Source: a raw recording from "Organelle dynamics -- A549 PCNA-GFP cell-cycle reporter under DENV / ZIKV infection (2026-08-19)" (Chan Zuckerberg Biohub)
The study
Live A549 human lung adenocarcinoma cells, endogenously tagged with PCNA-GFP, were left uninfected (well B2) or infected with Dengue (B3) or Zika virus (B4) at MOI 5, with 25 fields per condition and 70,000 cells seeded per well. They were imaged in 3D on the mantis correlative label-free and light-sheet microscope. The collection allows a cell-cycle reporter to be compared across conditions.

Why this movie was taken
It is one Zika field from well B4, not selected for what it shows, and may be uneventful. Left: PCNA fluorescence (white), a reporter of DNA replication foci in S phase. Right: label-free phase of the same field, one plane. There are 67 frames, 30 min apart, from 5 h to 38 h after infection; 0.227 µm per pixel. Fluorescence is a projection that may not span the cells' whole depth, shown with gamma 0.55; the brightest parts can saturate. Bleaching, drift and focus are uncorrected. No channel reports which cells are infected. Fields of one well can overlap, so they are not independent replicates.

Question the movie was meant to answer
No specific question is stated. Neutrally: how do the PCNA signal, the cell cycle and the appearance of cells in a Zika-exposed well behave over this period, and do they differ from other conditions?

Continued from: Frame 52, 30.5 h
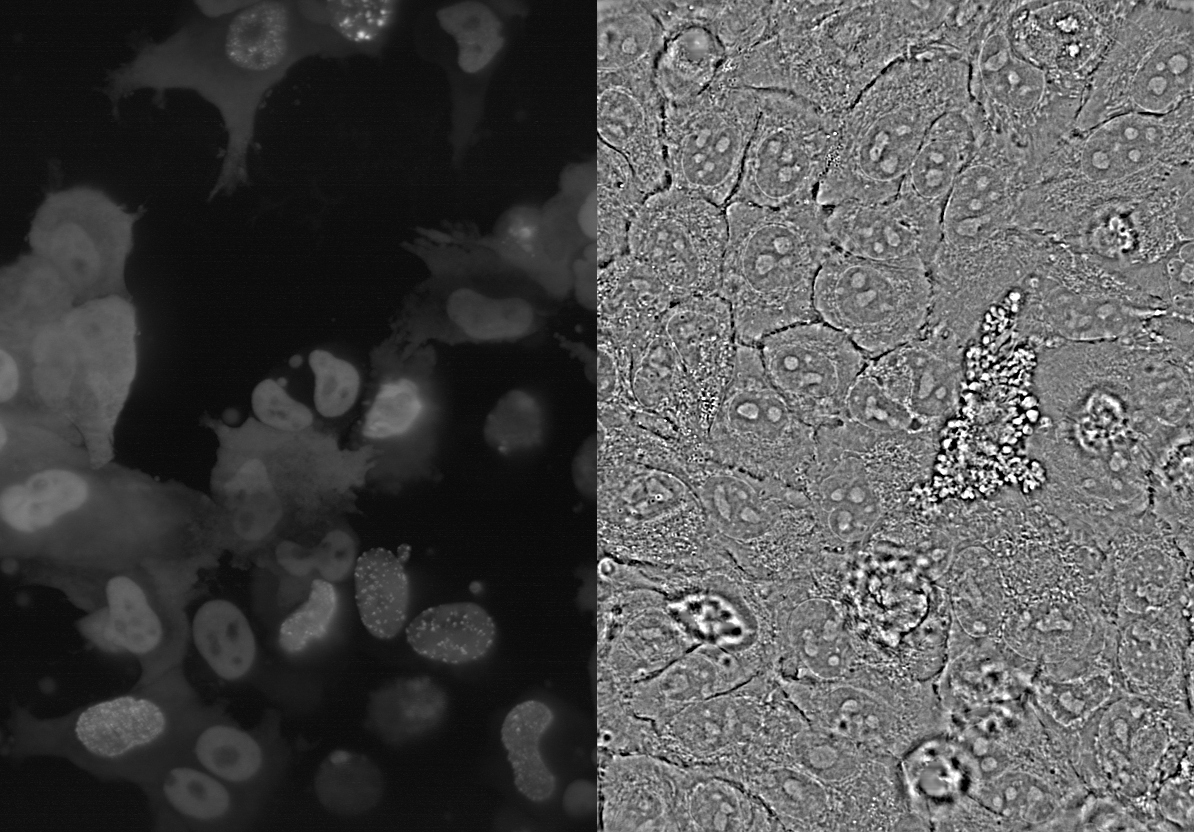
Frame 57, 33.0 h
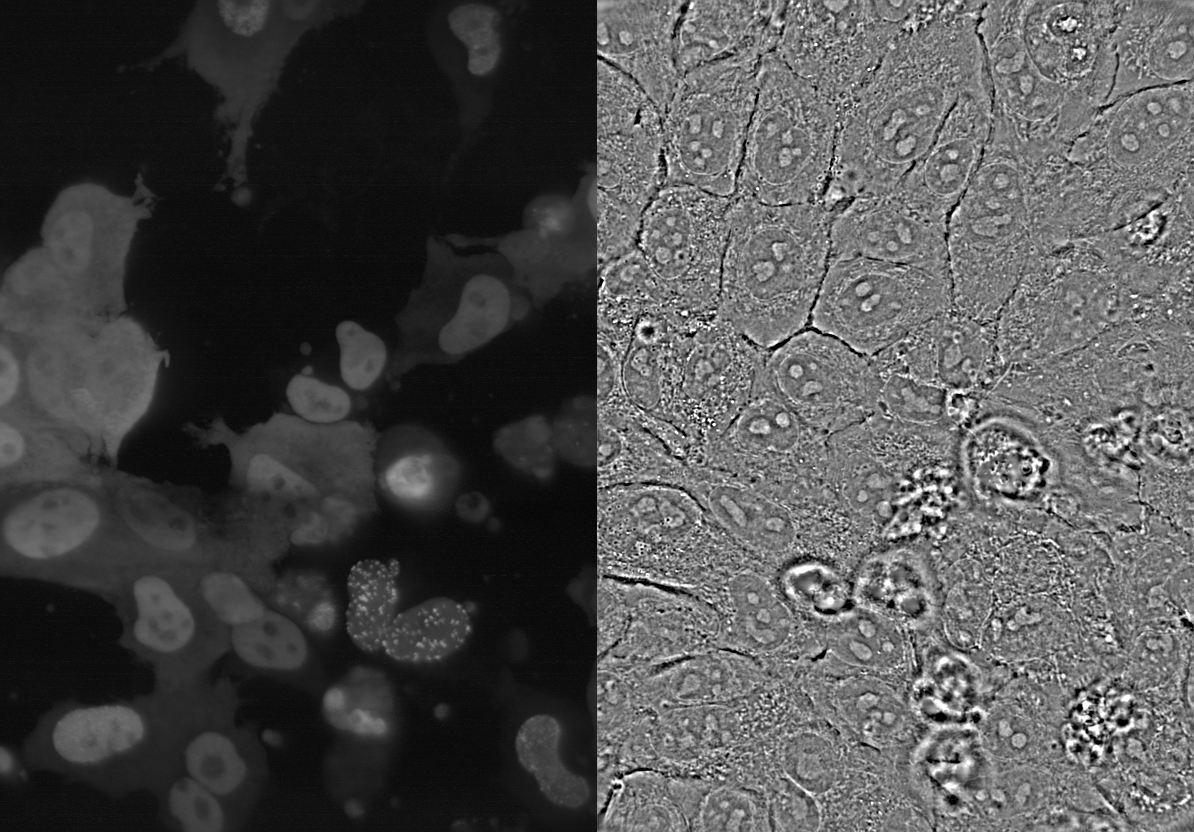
Death keeps spreading through this part of the sheet, and cells already dying pass from fragmentation to membrane failure. The elongated S-phase nucleus breaks into bodies by 31.0 h and leaves one compact, PCNA-bright ball by 32.0 h, supporting apoptosis. The large-nucleus cell loses its blebs and becomes a smooth sphere by 31.5 h, with faint PCNA around a condensed core, probably secondary necrotic swelling. A dim, lobed, non-replicating nucleus just above the S-phase pair loses its outline by 32.5 h as its cell turns granular, and a cell without visible reporter blebs apart at the lower right. Death is therefore not confined to S phase, though spread between neighbours is unproven.

The binucleate pair still replicates after about 26 h: its foci, weak at 31-32 h, sharpen again in both nuclei at 32.5-33.0 h, a second pause and restart that suggests stressed rather than orderly late replication. The lower-left nucleus, speckled since 22.5 h, fades to almost smooth by 33.0 h without a coarse late stage, so it may have finished S phase or stalled. I see no PCNA-reporting mitosis, and the lower left-edge nucleus remains undivided after about 10 h without foci, consistent with delayed or arrested G2.

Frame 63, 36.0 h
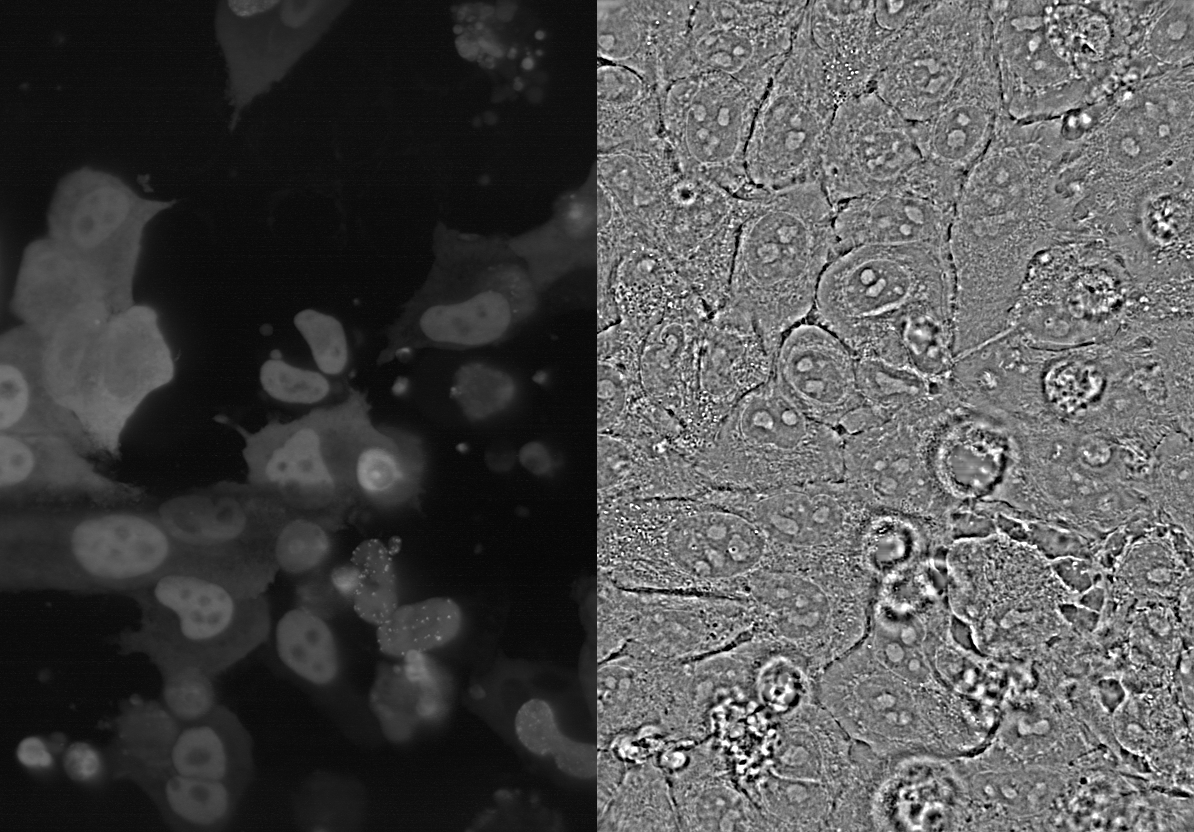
Death now reaches cells that have left visible replication as well as a cell still in S phase, with no PCNA-reporting mitosis. The lower-left nucleus, almost smooth at 33.0 h, narrows by 34.5 h, then breaks into bright bodies in a granular cell by 35.0 h. That fits apoptosis soon after its foci faded, without visible envelope breakdown first. An upper-right nucleus is in pieces by 34.5 h, leaving scattered PCNA bodies by 36.0 h. The granular cell above the S-phase pair becomes a smooth sphere with even PCNA within about an hour, probably swelling as its membrane fails.

The binucleate pair loses its larger sites, leaving sparse pinpoints almost 30 h after replication began. Both nuclei shrink while the surrounding cell retracts from its neighbours from 35.0 h, so early death is as plausible as S-phase exit. The large left-hand nucleus, probably the prolonged G2 cell, stays smooth and undivided.

Much of the unlabelled sheet remains flat, and one unlabelled upper cell pulls in at 34.5 h and shows what look like separating chromatin bars at 35.0 h, probably anaphase. The damage is patchy; its link to Zika remains unproven.

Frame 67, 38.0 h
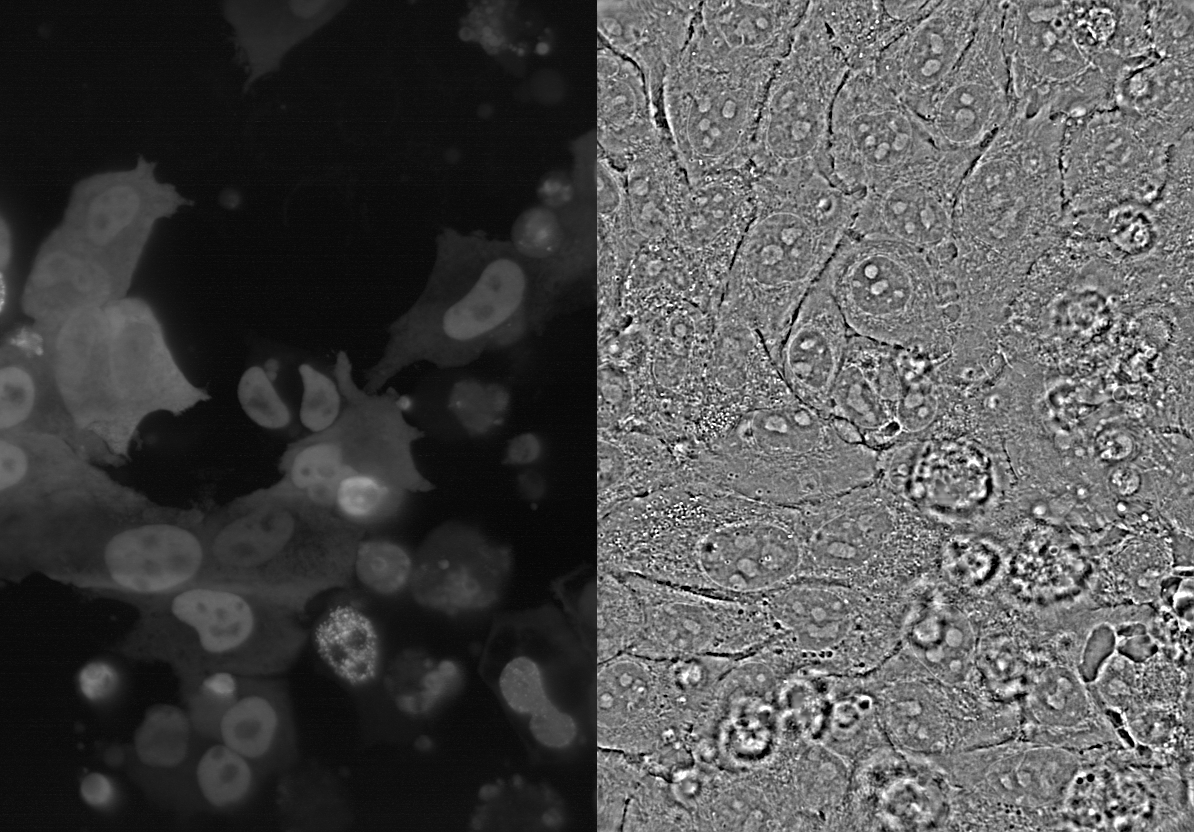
Death and new replication now occur side by side. The binucleate S-phase cell dies rather than completing replication: its pinpoint foci at 36.0 h blur by 36.5 h as the retracting cell turns into a blebbing, granular mass, and by 37.5 h only a rounded remnant with dim, scattered PCNA is left. This is probably apoptosis, ending about 30 h in S phase interrupted by two fadings of its foci, which points to failing replication in this already abnormal cell.

Right beside it, the oval nucleus stays smooth until 36.5 h, gains a few faint spots at 37.0 h and is packed with bright foci by 37.5 h, as clamps load onto newly fired origins. A dying neighbour and 37 h in a Zika-exposed well therefore do not prevent S-phase entry, though this cell may be uninfected.

An unlabelled upper-right cell shows a metaphase-like plate at 37.0 h, so mitosis persists, but its outcome is unclear. The large left-hand nucleus remains smooth and undivided about 15 h after its last foci. Attributing the late deaths to Zika needs an infection marker, and the delay must be weighed against uninfected cells.

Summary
These A549 cells duplicate their DNA and divide while PCNA clamps gather at replication sites, then disperse as synthesis ends. At 5 h about eight nuclei carry foci, and at 11.5 and 19 h about eleven or twelve. In cells that go on to divide, fine foci coarsen into large late-replicating sites and clear quickly; one well-followed S phase lasts about 12 h (12.5-25 h). Early on, cells enter mitosis about 1-2.5 h after losing foci, lose nuclear retention of PCNA, and form two daughters, two of which start S phase together after a G1 of about 4.5 h. Blebbing divisions at 18 and 22 h still succeed.

Deaths are sporadic from 9-10 h. From about 27 h they accumulate: cells become granular, fragment their PCNA-containing nuclei, and sometimes swell into spheres, consistent with apoptosis and then membrane failure. Several die during S phase or soon after foci fade. A binucleate cell with a micronucleus replicates from 6.5 h, fades and regains its foci twice, and dies at 36.5 h without finishing. About seven nuclei carry foci at 27.5 h and only one or two at 38 h, although one starts replicating at 37-37.5 h. Much of the sheet without visible reporter stays flat.

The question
The movie answers this partly. A Zika-exposed well keeps replicating and dividing for at least a day (S-phase entry at 6.5, 12.5, 14 and 19.5 h; mitoses at 5.5-7, 15-18 and 21.5-28 h), so infection imposes no early general block. Later, death increases, focus-bearing nuclei become scarce, and the last clear PCNA-reporting entry into mitosis is at 27.5 h, although unlabelled cells still divide or form plates at 35-37 h.

Compared with other fields, the late damage looks specific to the virus wells. Granular or refractile cells cover about 3-6% of this field after 30 h and about as much in a second Zika field, under 1% in three uninfected fields, and 7-10% in one Dengue field from about 23 h. Focus-bearing nuclei fall to one or two in both Zika fields but stay at about three to six in uninfected ones. In other work, Zika-infected A549 sheets also begin to round from about 24 h (PMC9431523). This supports a Zika effect but does not prove it cell by cell: infected cells are unmarked, each condition is one well, and the uninfected fields are sparser.

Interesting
1. Some cells never finish S phase. The binucleate cell replicates for about 30 h before dying, and a bean-shaped lower-right nucleus still has faint foci 24 h after starting; fifteen complete S phases measured automatically in uninfected fields last 12.5-20 h. Two other nuclei lose their foci without a coarse late stage and then die. Failed replication could result from infection or from pre-existing abnormality. In other work Zika causes DNA breaks in neural progenitors (PMC9606669), but this is untested here. Confidence is moderate for the timing, low for the cause. Test with EdU pulses, γH2AX and viral antigen.

2. G2 is not clearly lengthened by Zika. The gap from last foci to envelope breakdown grows from 1-2.5 h to 2.5-3.5 h near 25-27.5 h, and one cell remains undivided after 15 h, but uninfected cells measured the same way show gaps of 2-8 h, also longer late in the recording. Light dose or crowding could explain both. Confidence is moderate. Measure G2 in every well and in unilluminated controls.

3. Daughters born near 22 h keep much PCNA in the cytoplasm, one recovering by about 36 h and another still not at 37.5 h. Those born near 7 and 9.5 h, and one born at 28 h, re-import it within about 1-2.5 h. The slow import is therefore confined to some cells, not a general late effect. Prolonged G1, quiescence or damaged pores could explain it; in other work Zika infection depletes TPR, Nup153 and Nup98 by 24 h (PMC7354628). Confidence is low. Test with an import reporter and p21 staining.

4. Late deaths cluster among neighbours, and two of the cells dying in S phase at 29.5-30.5 h are sisters. Shared lineage, local viral spread or light dose could explain this. The clustering is moderately certain, the cause is not. Test with live infection and caspase reporters and lineage-aware spatial statistics.

